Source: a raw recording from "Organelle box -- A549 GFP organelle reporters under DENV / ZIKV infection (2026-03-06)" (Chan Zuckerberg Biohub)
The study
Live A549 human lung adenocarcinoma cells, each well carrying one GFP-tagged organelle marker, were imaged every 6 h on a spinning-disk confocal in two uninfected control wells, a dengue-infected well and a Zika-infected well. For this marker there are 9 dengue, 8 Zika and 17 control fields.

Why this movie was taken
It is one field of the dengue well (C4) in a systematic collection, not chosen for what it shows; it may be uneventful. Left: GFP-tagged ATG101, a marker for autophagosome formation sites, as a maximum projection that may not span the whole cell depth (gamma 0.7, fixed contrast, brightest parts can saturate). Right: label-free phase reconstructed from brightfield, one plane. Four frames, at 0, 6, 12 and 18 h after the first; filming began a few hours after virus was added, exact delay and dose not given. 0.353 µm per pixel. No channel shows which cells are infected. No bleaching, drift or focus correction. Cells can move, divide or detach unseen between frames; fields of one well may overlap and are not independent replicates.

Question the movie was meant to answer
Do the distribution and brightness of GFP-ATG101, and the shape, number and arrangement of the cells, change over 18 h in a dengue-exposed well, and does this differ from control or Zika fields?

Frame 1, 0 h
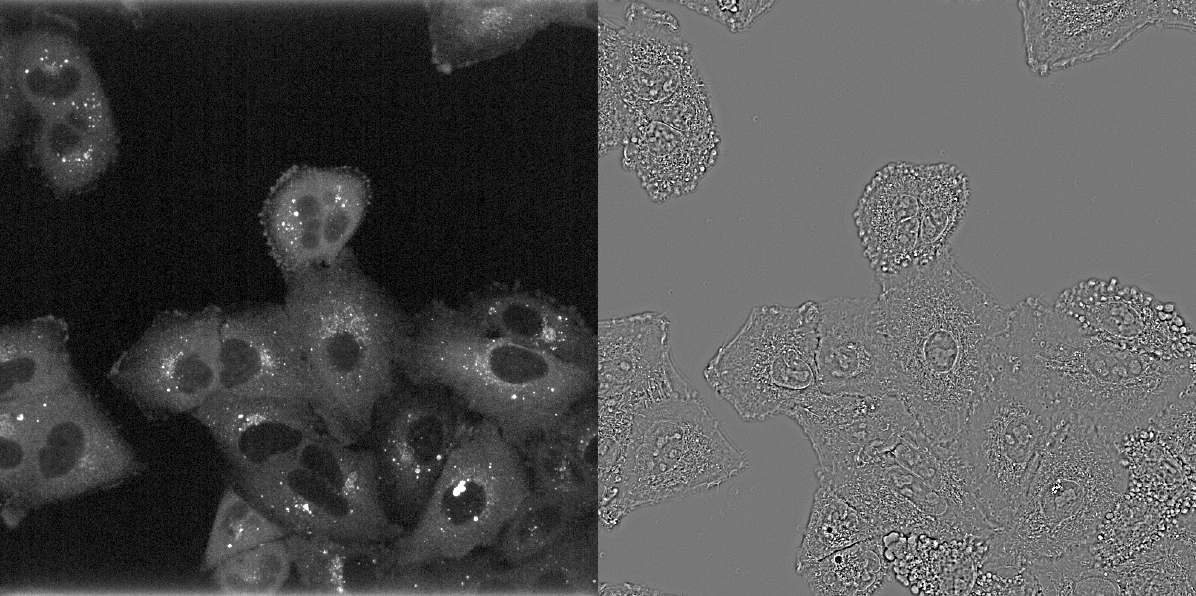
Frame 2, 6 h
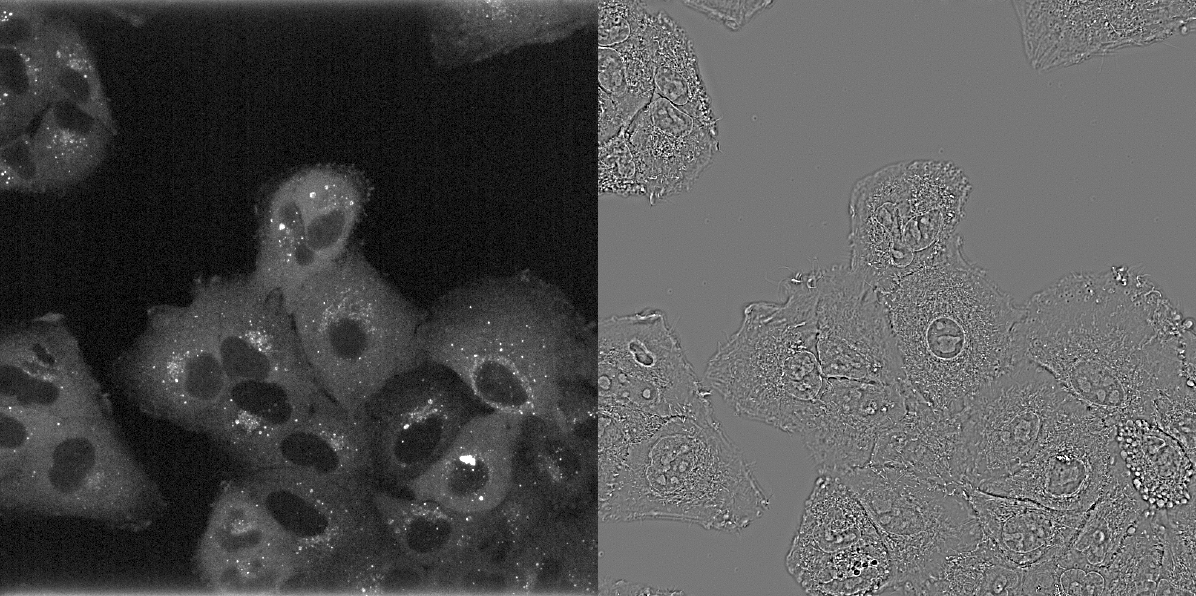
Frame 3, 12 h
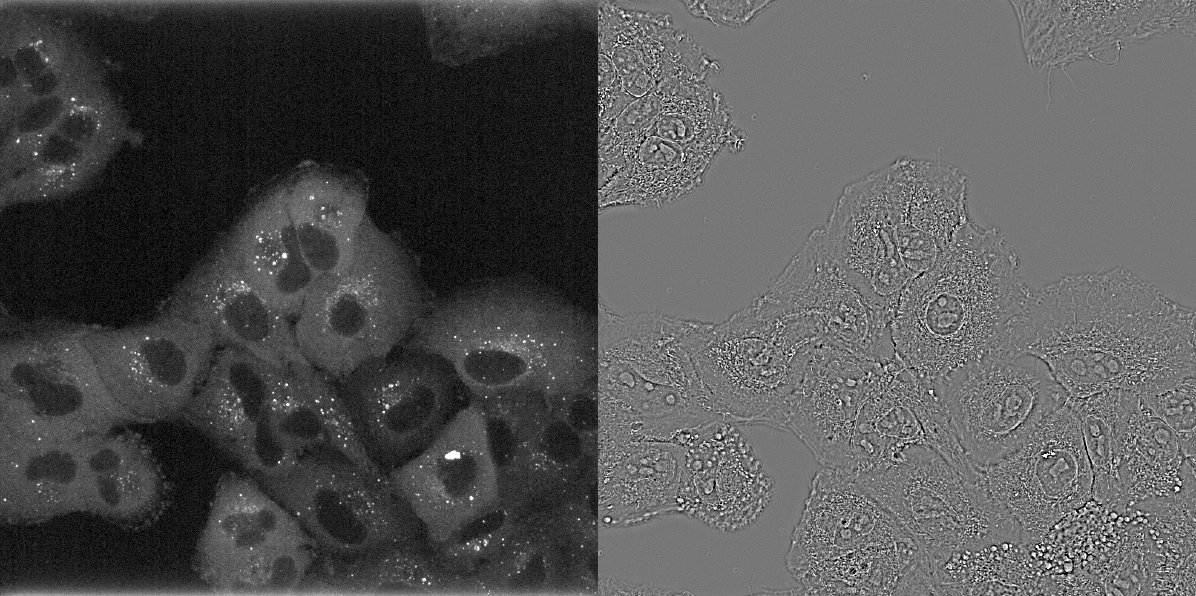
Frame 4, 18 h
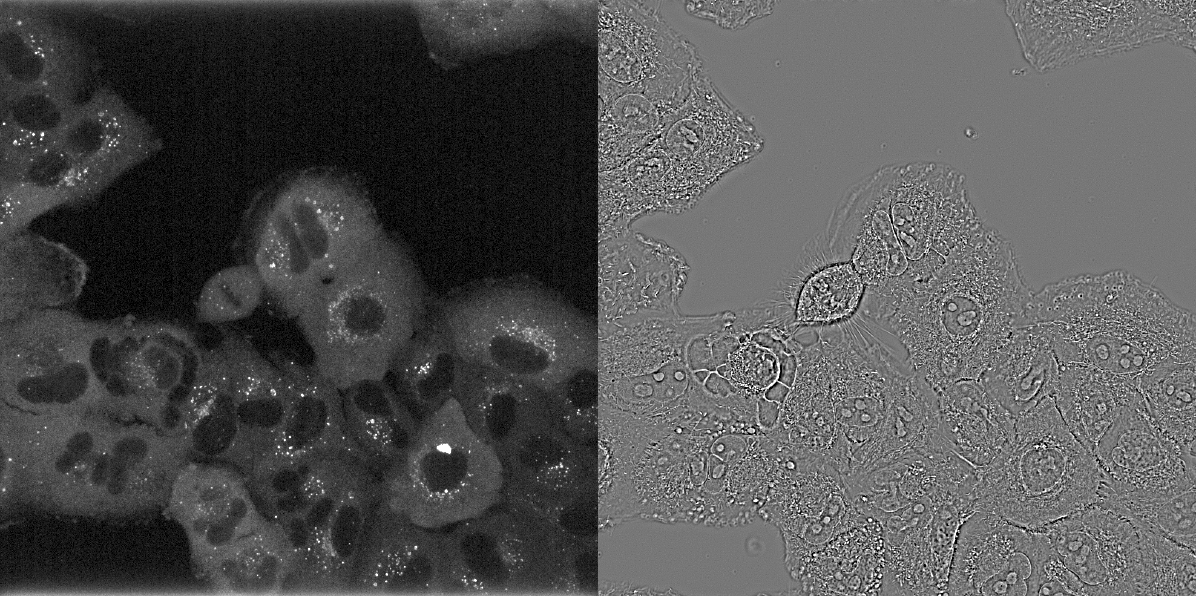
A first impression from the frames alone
A rounded, nucleus-containing body ringed by septated ATG101-free compartments. Seen: at 18 h ATG101-free compartments, divided by thin GFP-containing septa and sharply outlined in phase, surround a rounded body that has a nuclear profile and fine puncta. At 12 h a flat cell with a one-sided puncta cluster lay there. Inference: this could be cell-in-cell invasion (entosis), a cell rounding inside the sheet on retraction tethers, or macropinocytic or endolysosomal swelling. The body keeps a diffuse ATG101 pool and puncta, so it does not look lysed. No continuous ATG101 coat lines the compartments. That does not exclude entosis, because LC3 lipidation on entotic vacuoles is known not to need the ULK1 complex. The notes report similar cells in one Zika field, so the link to dengue is open.

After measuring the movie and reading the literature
A contracted cell ringed by clear compartments
In one dengue-exposed field, one flat lung cancer cell was replaced six hours later by a rounded, nucleus-containing body ringed by clear, thin-walled compartments over about the same area; two cells in one Zika-exposed field looked alike, but whether the clear spaces lie inside the cell, around it or inside a neighbour, and whether virus matters, was not settled.

The tests that would decide the mechanism cannot be run on these files: depth, membrane or fluid-phase label, infection marker, and frames between 12 and 18 h. What follows is therefore one confirmed appearance and a ranked, open explanation.

Seen: in 1 cell, in 1 of 4 frames, a rounded, granular, nucleated body about 18 µm across is surrounded by at least six clear compartments with thin shared walls. Phase and GFP agree. Inferred: it is the flat cell seen there at 12 h, because nucleus, puncta polarity and footprint match.

Where the compartments lie is uncertain. Wide open gaps (4 sampled) read 0.023-0.029 in linearised GFP, the compartments 0.040-0.065, body cytoplasm 0.158. That suggests thin cytoplasm over or under them. But three narrow open gaps read 0.048-0.060, so blur in the projection can produce the same value, and only the wider compartments (two here, four sampled in ZIKV_2) keep the argument. A rim of 0.14-0.18 faces open medium to the north, near body level; but on the west the brighter left cell directly abuts the ring, and on the east the rim (0.14) equals the neighbour (0.13). The gamma display was inverted for these values; the projection hides overlap and may omit part of the depth, so it could make open pockets look enclosed. It is unlikely to have produced the whole structure, since single-plane phase shows the same walls.

Vacuole formation in the cell's own edge around a contracting core leads (about 42%), with retraction leaving trapped pockets close behind (about 35%); a control field shows open retraction bays. Entosis into the left cell (about 15%) is not excluded.

Similar cells: 2 in ZIKV_2, one weaker in ZIKV_5, none seen in DENV_4 or in two control fields of seventeen. The count was by eye and unblinded, and both detectors failed on known cells. No difference between wells is claimed.

The record has no paper and searches found none. The nearest opened text is a review of Zika-induced ER-derived vacuolation and paraptosis-like death; a muscle-cell study and drug-induced methuosis in A549 are related. The primary Zika paper could not be opened. What is left as possibly new is the septated ring in A549, and that is only a shape. A z-stack and blind scoring of all 34 fields are the next steps.

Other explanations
1. Rounding or retraction inside the sheet, with medium pockets bounded by neighbours and tethers, about 35%. For: footprint match; direct contact of compartments with the left cell; angular shapes; narrow open gaps as bright as small compartments; a tethered neighbour with a metaphase-like bar; open bays with tethers in control uninfected1_4. Against: wide compartments are brighter than wide gaps; rim toward open medium; nuclear profile kept, so not metaphase. 2. Entosis or cell-in-cell with the left cell as host, about 15%. For: left-cell cytoplasm abuts the ring, no clear seam at 18 h, body intact. Against: no displacement into another territory, several chambers, no evident crescent host nucleus, rim below left-cell level. 3. Two overlapping cells, about 5%. Against: phase and GFP agree, and 2 cells in ZIKV_2 repeat it. Remainder: other. Virus-driven paraptosis-like vacuolation is a possible cause of the leading explanation; untested.

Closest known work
Nearest opened: PMC6971992, a review stating that time-lapse and electron microscopy showed extensive ER-derived vacuoles and paraptosis-like death in Zika-infected cells; same virus family and clear vacuoles; the passages read describe no septated peripheral ring, no dengue case and no ATG101. Its primary source, Monel et al. 2017 (PMC5470047), was tried and is not open. PMC7508361, opened: Zika-infected human myoblasts, strong vacuolation by electron microscopy at 48 h. PMC9267113, opened: A549 cells vacuolate within 4 h of Jaspine B, methuosis; drug, not virus. PMC7822940, opened: entotic vacuoles and LC3, the rival. PMC9640912, opened: live ER imaging in dengue infection, no match for vacuole, rounded or A549. Abstracts only: PMC4329815, macropinosome vacuoles; PMC8121593, vacuolated monocytic phagocytes in dengue-exposed blood. Left as possibly new: only the septated ring around a contracted nucleated core in A549.

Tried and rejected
The first version claimed that compartment GFP exceeds open gaps in general; the width-matched test limits this to wide compartments. It also relied on a rim around the complex; the angular profiles show no body-level rim on the west. A flat-interior detector missed all known cells and gave two unrelated spots, in ZIKV_2 and ZIKV_5; a ridge-and-hole detector gave 13 hits, mostly elsewhere, including one control hit and not the compartments. Both discarded. A whole-frame shift of exactly zero may be fixed pattern and was not used. Some points in a check were mislabelled ((85,380) is left-cell cytoplasm, (75,400) its nucleus) and were reassigned from the maps in checks. One ZIKV_2 point (0.123) fell on puncta or a septum. A gap seed in frame 3 and two nuclear seeds were not dark enough to score.

